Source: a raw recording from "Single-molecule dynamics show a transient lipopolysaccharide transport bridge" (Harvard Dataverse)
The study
The authors label one subunit at a time (LptA, B, C, D or E) of the machine that carries LPS from the inner to the outer membrane, and film single molecules in bacteria, inferred to be live Escherichia coli. Some recordings are fast, for tracking; others are slower, for spot lifetimes.

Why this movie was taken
It is one of several lifetime recordings of LptC, the inner-membrane-anchored subunit, in untreated cells. Grey is labelled LptC (tag and dye unknown). In TIRF only the cell side next to the coverslip is lit; cell outlines are not shown. Exposure was 500 ms with dark gaps between exposures; 150 frames, 1.25 s apart on average but uneven (1.04-2.91 s), 0 to 185.9 s, the start of a 192-frame, 240 s recording. No stimulus is recorded. The view is a spot-rich 30.7 µm square from an 82 µm field, enlarged to 0.080 µm per pixel, lightly smoothed, static background subtracted, with fixed contrast; the brightest objects saturate. There is no bleach or drift correction. Spots can also vanish by bleaching, blinking or leaving the lit zone; some may be dye stuck to the glass.

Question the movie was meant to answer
How do individual LptC spots behave over time, and how long does each stay visible in one place?

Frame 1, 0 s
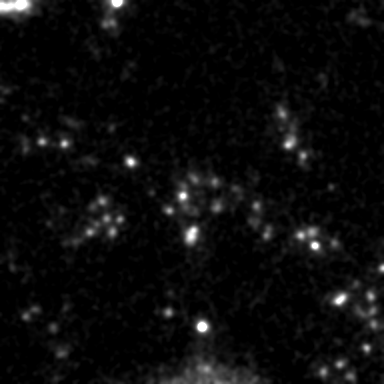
LptC links the two ends of the LPS export machine. From other work, the ATP-driven transporter LptB2FG pulls LPS out of the inner membrane and passes it to the periplasmic domain of LptC, which is anchored by a single transmembrane helix. LptC passes it to LptA, whose similar fold extends the bridge across the periplasm to LptDE, and LptDE inserts LPS into the outer leaflet of the outer membrane. LptC in an unbridged complex should diffuse in the fluid inner membrane, whereas a completed bridge would tether it to the nearly immobile outer-membrane proteins. How long a spot stays put could therefore report bridge lifetime, once bleaching is accounted for.

In these untreated cells, some LptC already appears confined: a 500 ms exposure would smear a freely diffusing molecule, yet many spots are compact. Several lie in groups a few micrometres across, probably marking single cells or small clusters of cells. Fainter haze between them may be mobile LptC or molecules deeper in the lit zone. The brightest spots, including isolated ones and an elongated pair beside the central group, may hold several labels or be dye stuck to glass. One frame cannot show persistence or prove that any spot is a working bridge.

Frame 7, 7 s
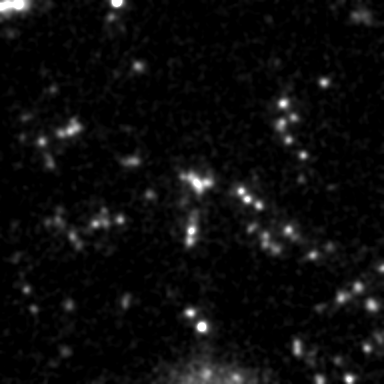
Within each cell, LptC is largely mobile. Most spots rearrange from one exposure to the next while staying within the same few-micrometre groups, as expected for protein moving in a membrane that bounds it. A typical inner-membrane protein could cross much of a cell width between exposures, so a spot that reappears nearby may not be the same molecule.

A minority of LptC holds still. One spot at the lower end of the upper-right group stays in place throughout, and so does one at the edge of the left-hand group; these are candidates for bridged LptC. A bright spot in the group right of centre holds for about 6 s, then is gone, with a dimmer one about 0.8 µm away: either release and diffusion, or bleaching beside another molecule. The steady round isolated spot still fits stuck dye.

By contrast, the elongated pair changes shape and brightness, and another isolated spot disappears and returns, so my stuck-dye suggestion is weaker for both.

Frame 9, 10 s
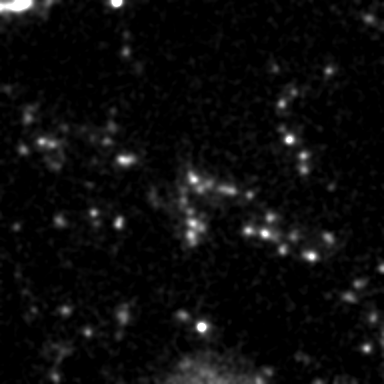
Some LptC now separates clearly into a tethered fraction against a mobile background. In the upper-right group, three spots, including the lower-end one noted earlier, hold their positions within about 0.1 µm from 7 to 10 s, while two others between them disappear. Freely diffusing inner-membrane protein would rarely stay so still, so these LptC molecules are probably anchored, perhaps through LptA to outer-membrane LptDE. The middle still spot brightens by 10 s; a second label passing by or dye fluctuation could explain that. The left-hand edge spot also persists.

Holding can end abruptly. In the chain right of centre, one spot keeps its place through 9 s, then is missing at 10 s; a short streak and a dimmer spot appear nearby. Bridge release followed by diffusion fits, but so does bleaching beside unrelated molecules.

The steady round spot is unchanged, while its neighbour vanishes and a fainter spot reappears about 0.6 µm away, so mobile LptC may share that site; stuck dye remains possible.

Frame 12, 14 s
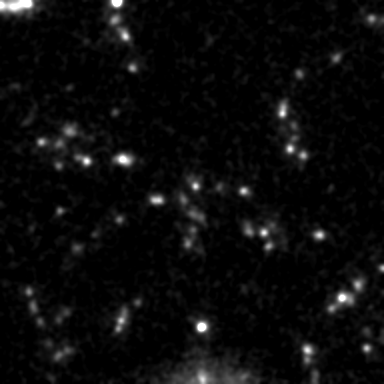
LptC keeps exchanging between still and mobile behaviour, and still spots now end at different times. The longest-held candidate for tethering is the lower-end spot of the upper-right group, lit within about 0.1 µm in every exposure since 0 s at steady brightness, as expected for one LptC anchored through LptA to LptDE. The left-hand edge spot does the same. A bright mid-chain spot right of centre also holds from 10 to 14 s while its neighbours change almost every exposure.

Other stays in the upper-right group show how individual these lifetimes are. The spot that brightened at 10 s holds through 12 s and is gone by 14 s. A new spot appears about 0.7 µm from it at 11 s and then stays; because both are visible together, it is not simply the first one relocated. It could be newly captured LptC, or a label recovering from a blink. Bleaching could explain the loss. A shifting label just below the lower-end spot is gone by 11 s and was probably mobile.

Mobile LptC probably also makes the short-lived curved streak at left at 12 s. The steady isolated spot is unchanged.

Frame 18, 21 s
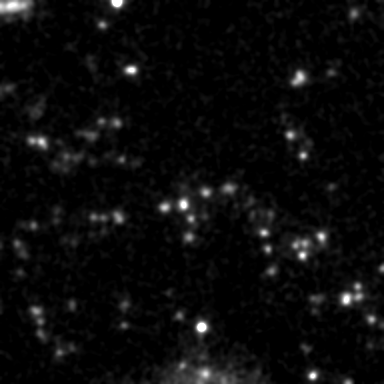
Tethering now separates clearly from mobility in duration: a few LptC molecules outlast many rounds of rearrangement around them. The lower spot in the upper-right group has been present in every exposure since 0 s, within about 0.1 µm and at steady brightness, while the other bright spots there rearrange. The left-hand edge spot has held equally long. The mid-chain spot right of centre has stayed since 10 s, roughly 11 s in all. Anchoring through LptA to LptDE remains the likeliest explanation, though stuck dye is not excluded.

New residences begin too: an isolated upper-left site, dark at 13 s, is lit from 14 s in every exposure. Others are shorter. About 1.3 µm from the mid-chain spot, one LptC spot brightens at 20 s and is gone at 21 s, leaving only faint haze; another nearby site holds from 19 to 21 s. Because the mid-chain spot persists, a general focus change cannot explain the loss, but release and bleaching both can.

The lower-right group warns against linking distant frames: its bright spot dims sharply at 16 s, and the one there at 21 s is about 0.3 µm away, after intervening rearrangement, so it is probably a new arrival.

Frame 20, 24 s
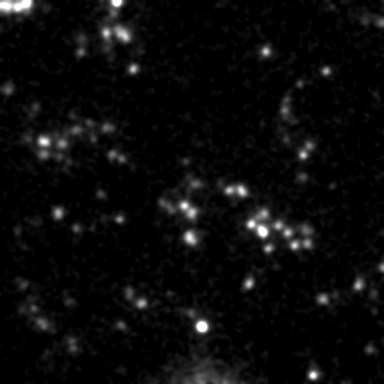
LptC tethering outlasts another round of reshuffling. The lower spot of the upper-right group has now held for the whole 24 s, and the mid-chain spot right of centre is about 14 s into its stay; both remain within roughly 0.1-0.2 µm. A dimmer spot about 1.3 µm from the mid-chain one has stayed since 19 s, so two LptC molecules in this chain may be anchored separately.

At 24 s the mid-chain spot brightens and elongates, so a second label probably overlaps it. A bright molecule about 1.4 µm away at 22 s is missing from that position at 24 s and could have diffused in, but the link is unproven.

In the upper-right group, the upper spot holds to 22 s and is gone at 24 s, when a faint arc appears beyond it, probably mobile LptC following a cell's curved membrane. Release or bleaching could explain the loss. In the group just right of the chain, two positions occupied at 21 s are lit again at 24 s after rearranging at 22 s, so reoccupation alone does not show continuous binding.

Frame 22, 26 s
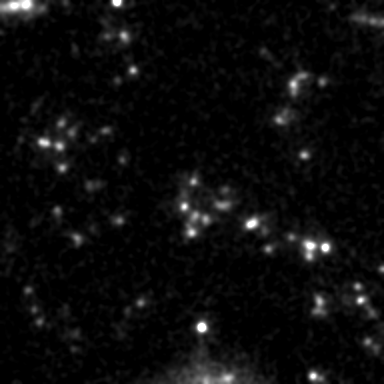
One well-followed LptC residence, mid-chain right of centre, has probably ended. At 25 s the spot is reduced to a faint patch, still faint at 26 s, giving about 14 s of bright occupancy since 10 s. Two neighbours, including the dimmer spot seen since 19 s, keep their exact positions, so neither drift nor defocus explains the loss. The drop fits release from LptA or bleaching. As a second label probably overlapped it at 24 s, which molecule left when is uncertain.

Anchoring continues elsewhere. The lower spot in the upper-right group has not moved since 0 s, now 26 s, and a bright spot at the left edge of the central group has held since 21 s.

Above that upper-right spot, the arc becomes a beaded line about 3.4 µm long, then two curved patches. Typical inner-membrane diffusion would probably not carry one molecule that far in 500 ms, so several mobile LptC molecules along one cell fit better. An isolated spot beyond the group is lit at 24 and 25 s, then leaves only a faint streak, suggestive of release.

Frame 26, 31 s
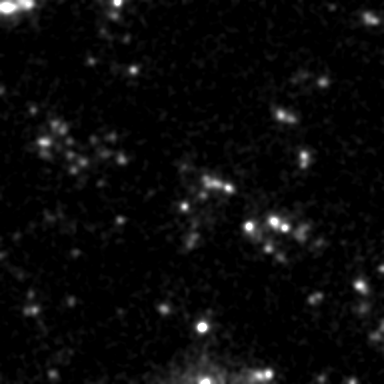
The tethered and mobile pools of LptC persist side by side. The lower spot of the upper-right group keeps its place in every exposure, now 31 s, even as a dimmer, probably mobile molecule appears about 1.5 µm away at 30 s and one lies 0.7 µm away at 31 s. The left-edge spot of the central group, lit since 21 s, also holds, as do the dim chain spot since 19 s and the isolated upper-left spot since 14 s. Anchoring through LptA to LptDE fits these, though stuck dye is not excluded for the isolated one.

Brightness alone is no sign of tethering. In the central group's lower part, LptC brightens at 29 s, shifts about 0.3 µm and peaks at 30 s, leaving only a faint smear at 31 s. Several mobile labels briefly overlapping probably explain this, although bleaching could contribute. The beaded line above likewise suggests several molecules along one cell.

Near the isolated streak's site beyond the upper-right group, nothing compact is visible at 27 s, and a dim spot is visible in only one exposure, at 28 s; blinking or a brief revisit is therefore as likely there as release. Further out, a compact spot follows a streak at 27 s and then stays to 31 s, possibly new capture.

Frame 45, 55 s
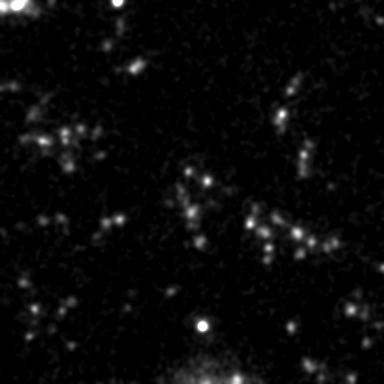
A few LptC sites now look anchored for tens of seconds. The lower spot of the upper-right group has been lit in every exposure since 0 s, 55 s in all, within about 0.1 µm. The left-hand edge spot has lasted equally long, the isolated upper-left spot since 14 s and the dim chain spot since 19 s; the chain's left-end spot and the bright spot above the upper-right anchor also stay within about 0.2 µm from 32 s. Tethering through LptA to LptDE would explain this. The upper-right anchor, the dim chain spot and the upper-left spot keep a nearly constant brightness between brief brightenings, so single long-lasting labels with others passing by fit better than successive molecules reusing each site.

Other stays end. The left-edge spot of the central group, lit since 21 s, holds to 40 s, but by 42 s its site is empty, with a spot about 0.8 µm away. The nearby fixed sites rule out drift, leaving release or bleaching.

LptC remains plentiful despite continued illumination, so mobile molecules from unlit membrane probably replenish the view. The steady isolated spot gains a neighbour about 0.9 µm away at 51 s, gone by 55 s; stuck dye remains possible.

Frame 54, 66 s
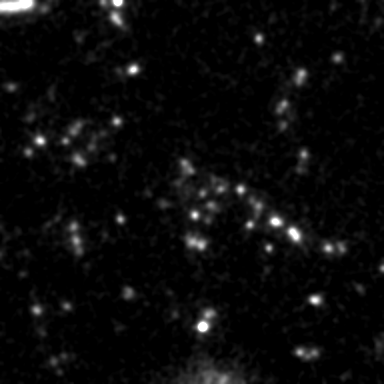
LptC turnover is fast around a few long-lived anchor sites. The lower spot of the upper-right group stays within about 0.1 µm in every exposure, now 66 s since the movie began. The chain's dim spot has likewise been lit in every exposure since 19 s, and its left-end spot holds for at least 35 s. Anchoring through LptA to LptDE fits. The left-end spot's changing brightness suggests overlap by passing labels, whereas the anchor and the dim spot are steady enough to be one label each.

Other stays are brief. About 1.2 µm from the left-end spot, LptC occupies one site from 57 to 62 s and is missing by 65 s. Above the upper-right anchor, a site occupied since about 32 s holds to 65 s and dims by 66 s as labels appear on either side. Release or bleaching could explain both.

The chain's bright pair at 66 s was only a dim smear at 65 s, so these labels have just arrived, probably by diffusion. The steady isolated spot's neighbour vanishes, then returns nearer, consistent with mobile LptC in a cell beside it, although the steady spot itself may be stuck dye.

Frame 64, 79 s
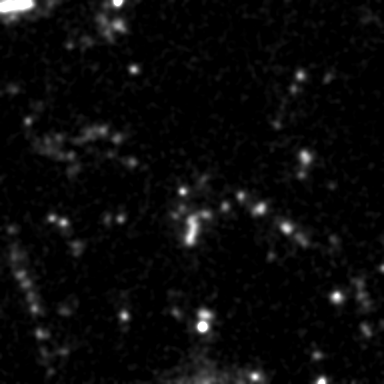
Long stays of LptC continue beside short ones, and several end within a few seconds of each other. The upper-right anchor site is still occupied, 79 s since the movie began, and a dim spot between the left-hand and central groups has also been lit at one position throughout. The upper-right signal broadens and shifts about 0.3 µm by 79 s, probably because another label overlaps it.

Near the chain, the dim spot below it holds to 72 s and is missing at 74-75 s, ending a stay of about 53 s in which it was lit in every exposure. The left-end stay also ends: its site fades, is empty at 75 s, and a spot about 0.6 µm away appears by 79 s. The left-hand edge spot, held since 0 s, goes soon after 75 s. The persisting sites argue against focus loss, leaving release or bleaching for each. In the central group, LptC newly occupies a fixed site from 75 to 79 s, possibly by capture.

Mobile LptC probably forms the 2 µm central streak and the roughly 6 µm beaded line at far left, the latter likely several molecules along one or two cells. The right member of the chain's bright pair of 66 s stayed until 70 s, so it was at least briefly confined.

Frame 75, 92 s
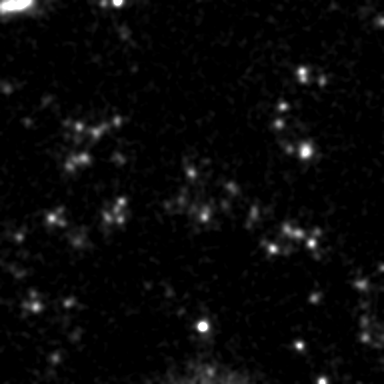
LptC is repopulating one region while a few sites stay fixed. The chain right of centre thins to scattered dim spots by 84 s, then at 85 s a beaded line roughly 6 µm long appears, with other spots alongside. Separate spots at 87 s support several mobile molecules along one or more cells over a single fast-moving one. One spot at the chain's lower-right end then holds within about 0.1 µm from 87 to 92 s, possibly new capture through LptA.

The upper-right anchor site is still occupied, 92 s since the movie began; its brightening and 0.2 µm shift at 92 s suggest another label overlapping it. The site between the left-hand and central groups also remains lit.

A long stay ends: the isolated upper-left spot, lit in every exposure since 14 s at steady brightness, drops to about half at 84 s and is gone at 85 s. A single label bleaching or leaving during that exposure fits the one abrupt loss after about 70 s. LptC at the lower end of the central streak persists there, brightest at 84 s, and is gone at 85 s. With other sites persisting, release or bleaching fits both better than defocus. About 35 LptC spots are now visible per exposure, against about 45 at the start, so bleaching is probably outpacing replenishment.

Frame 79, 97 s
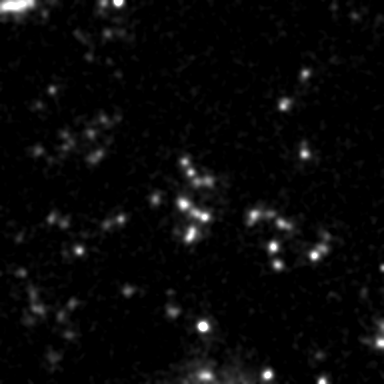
LptC sites stay fixed while mobile molecules come and go around them. In the central group, an upper and a lower spot about 3.7 µm apart hold within 0.1 µm in every exposure from 92 to 97 s, the behaviour expected if LptC is tethered through LptA to LptDE. Their surroundings keep changing, and by 97 s a beaded arc and a bright line have formed around them, probably mobile LptC passing along the cell membranes.

The upper-right anchor, now 97 s since the movie began, dims and returns to within about 0.1 µm of one position, so the extra signal at 92 s was probably a second label passing by. The spot above it also holds.

At the chain's lower-right end, the stay first seen at 87 s lasts to 95 s and is gone at 96 s; release or bleaching fits. A site 1 µm away is lit at 94 s, empty at 95 and 96 s, then lit again at 97 s, so blinking or rapid reoccupation can make one site look like two separate stays.

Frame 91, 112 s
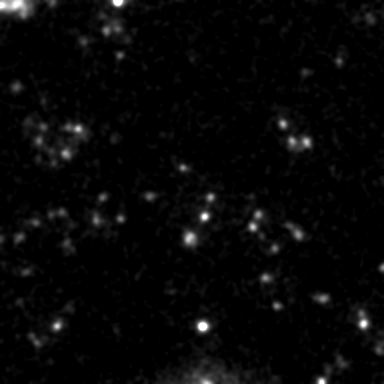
Tethering still ends one LptC site at a time: a stay followed from the first exposure has now finished. The upper-right anchor is lit in every exposure from 0 to 102 s within about 0.1-0.2 µm, at nearly constant brightness, and its place is dark from 103 s. Such a single drop fits one label that bleached or was released. From 104 to 112 s LptC instead holds about 0.9 µm away. Dim LptC was already seen there at 98 s while the anchor was still lit, so this is probably a different molecule, captured nearby, and not the anchor carried along by a shift of the cell. Fixed sites elsewhere exclude drift of the view.

In the central group, the lower spot stays within about 0.1 µm in every exposure, the same residence seen since 92 s, while the upper spot is lost by 102 s. The site between the left-hand and central groups also remains lit.

Mobile LptC repeatedly rebuilds the chain as beaded lines. One site below it is lit at 97 s, empty at 100 s, lit at 102 and 105 s, then empty at 107 s, so blinking or reoccupation still confuses lifetimes there.

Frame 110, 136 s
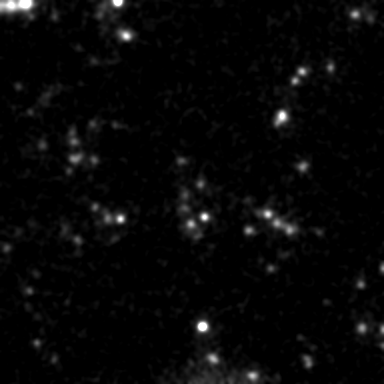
LptC tethering is redistributed among sites rather than lost overall. The sharp central-group spot, the lower one followed since 92 s, stays within about 0.1 µm in every exposure, a stay near 44 s. The dim site between the left-hand and central groups is also still lit, at one steady level with brief brightenings that passing labels would explain. Both fit anchoring through LptA to LptDE.

The upper-right group shows turnover. Two of its three bright spots at 112 s are gone from their positions by 116 s. The third, the probable successor of the long anchor, dims at 116 s but keeps returning to within about 0.3 µm of the same position until 131 s, some 27 s after it first held there; it is gone at 132 s. Release or bleaching could explain these losses. Beyond the group, a site unlit at 112 s is occupied in nearly every exposure from 115 to 136 s, possibly new capture, with passing labels adding brightness.

Mobile LptC redraws the chain, thinning it at 129 s and repopulating it by 132 s, so bleaching has not exhausted the supply. The steady isolated spot, unchanged throughout, increasingly looks like stuck dye.

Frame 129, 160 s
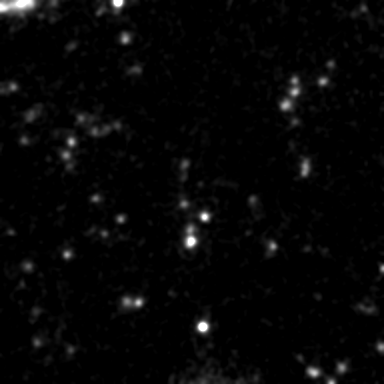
A small, firmly held fraction of LptC persists while the mobile pool keeps reshuffling. The sharp central-group spot stays within about 0.1 µm in every exposure, a stay near 68 s since 92 s. About 1.5-2 µm below it, LptC instead shifts by several tenths of a micrometre, dims at 156 s and is bright again at 160 s. That contrast fits a bridge through LptA to immobile LptDE beside mobile or briefly confined molecules. The site beyond the upper-right group, occupied since 115 s, also holds at a steady level for about 45 s so far, and the dim site between the left-hand and central groups stays lit. In the left-hand group, one site becomes steadily occupied from about 157 s, possibly new capture.

Elsewhere occupancy is brief. The brightest upper-right spot of 136 s is gone by 140 s; LptC appears about 0.5 µm away at 143 s, is absent at 147 s and appears about 0.3 µm away at 152 s, suggesting repeated visits. The chain's left-end site is bright at 142 s, empty at 146 s and dimly lit at 147 s, and by 160 s the chain is sparse.

LptC appears 1-2 µm from the steady isolated spot at 140, 147 and 156 s, so a cell with mobile LptC probably lies beside it; that does not place the steady spot in the cell.

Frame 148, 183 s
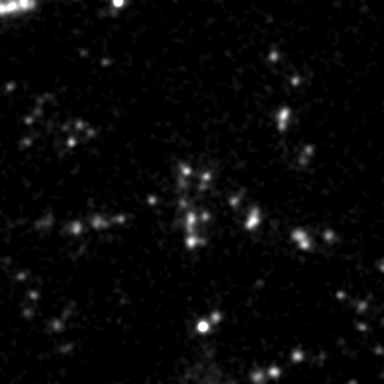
One of the most firmly held LptC sites finally weakens. The sharp central-group spot stays bright in place to 180 s, about 88 s after it settled, then falls to roughly 40% of its level over about three exposures, by 183 s, without moving. Blinking or bleaching of one of several labels fits this better than simple release, which would let the molecule diffuse away. A left-hand group spot, steadily lit since about 157 s, holds within about 0.1 µm to 183 s, and the site beyond the upper-right group has now been occupied for about 68 s; both are as expected for LptC anchored through LptA to LptDE.

New holding also appears. At lower right, one site empty at 160 s is occupied for most of the time from 166 to 183 s, but dark at 175 and 181 s, with LptC about 0.5 µm away from 162 to 165 s, possibly just before capture. In the upper-right group, a spot holds from 164 to 172 s, is missing at 176 s and is back within about 0.3 µm at 180 s, consistent with reoccupation.

Mobile LptC repopulates the chain and rearranges it repeatedly. It also reappears beside the steady isolated spot at 167, 180 and 183 s. These visits line up along one cell whose midline passes about 0.9 µm from the steady spot, so that spot probably sits just outside the cell, as stuck dye would.

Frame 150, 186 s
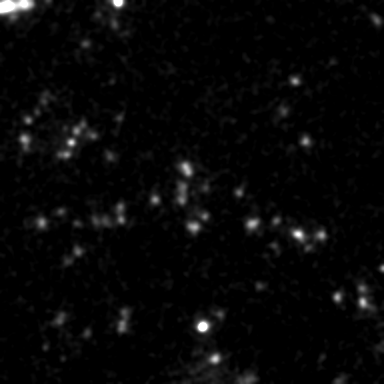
LptC ends the movie as it began, as a shifting mobile pool with a few fixed molecules. The left-hand group spot has not measurably moved since 183 s, making its apparent stay about 29 s since 157 s; it is still lit at the end, so this is only a minimum for anchoring through LptA to LptDE. In the central group, a dim spot, probably what remains of the long-lived sharp one, also keeps its exact position at a steady reduced level, supporting loss or blinking of one of several labels over release.

Around it LptC moves freely: the bright lower spot is gone by 185 s, and at 186 s one appears about 1.2 µm away, though a link is unproven. Two chain labels at 183 s give way to one very bright spot at 185 s, then a dimmer one, as expected for brief overlap. In the upper-right group, the spot held since 115 s is still in place, about 71 s and again only a minimum, while the bright pair merges and fades by 186 s, so release or bleaching fits better than defocus.

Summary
LptC carries LPS from LptB2FG toward LptA. A completed LptA bridge to outer-membrane LptDE should tether LptC, whereas unbridged LptC should diffuse; in other work, an inner-membrane protein coupled to outer-membrane proteins takes on their restricted mobility (PMC5852019). The movie shows both behaviours throughout. Over time the labels trace out rod-shaped cells. Most rearranged between exposures within these cells, and beaded lines at 25 s and 85 s suggest several mobile molecules along one or more cells. A minority held still:
- the upper-right anchor, lit in every exposure from 0 to 102 s
- the left-hand edge spot from 0 to about 75 s
- the isolated upper-left spot from 14 to 84 s
- the dim chain spot from 19 to 72 s
- the mid-chain spot from 10 to 24 s
- the sharp central spot from 92 to 180 s, dimmer but in place to 186 s
- a site beyond the upper-right group from 115 s, and a left-hand spot from 157 s, both to the end

Stays ended at different times while nearby sites persisted, and new sites filled. Visible spots fell from about 46 to about 33 per exposure by roughly 100 s, then levelled off, as expected if bleaching is partly offset by mobile LptC from unlit membrane. No lasting shift between held and mobile LptC was evident. Without LptA or LptD labels, bridging remains an inference.

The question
This movie answers partly. When spots are linked by position through all 150 exposures, about 80% of roughly 3,600 visits last one exposure, 60 last at least 6 (about 7 s) and 23 at least 15 (about 19 s). Shuffling the exposure order leaves only 6 of the longest class, two of them the permanently lit spots, so most long holding is not chance reoccupation. The upper-right anchor, the upper-left spot and the dim chain spot kept nearly constant brightness and then ended abruptly, as single labels would. The durations are apparent: bleaching was not measured, some sites went dark and relit (94-107 s), passing labels overlapped others, and stays were cut off by the start or end of the movie. Holding is also not proof of a bridge: the inner-membrane protein TonB is confined to about 0.27 µm even without ligand (PMC5147803), and a 500 ms exposure could average such motion into a still spot. The steady isolated spot, lit from 0 to 186 s about 0.9 µm from a cell's midline, is probably stuck dye. These data do not give a bridge-release rate.

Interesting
1. *A site that never goes dark.* LptC signal lies within about 0.1 µm of one site between the left-hand and central groups in nearly every exposure from 0 to 186 s, at a steady dim level with brief brightenings. One unusually long-lived, well-anchored label with others passing by fits better than repeated recapture. The persistence is clear; the cause is uncertain, because stuck dye under the cell could look similar. Two-colour LptC/LptD imaging and LptA depletion would test this.

2. *Dimming without displacement.* The sharp central spot falls to roughly 40% of its level between 180 and 183 s but keeps its position to 186 s. Several LptC molecules, perhaps in neighbouring bridges, may share a site. The dimming is clear, but the cause is uncertain because one dye can change brightness. Bleach-step counting against a single-dye standard would help.

3. *Refilling of the chain.* The chain thins by 84 s, fills as a beaded line at 85 s, and thins and refills again at 129-132 s. Its spot counts vary no more than chance arrivals would give, its brightness keeps memory for only about 1-3 s, and it changes largely independently of the other cells, so random arrivals of mobile LptC suffice; a coordinated burst is not needed. Faster imaging with a membrane stain would show where the molecules come from.

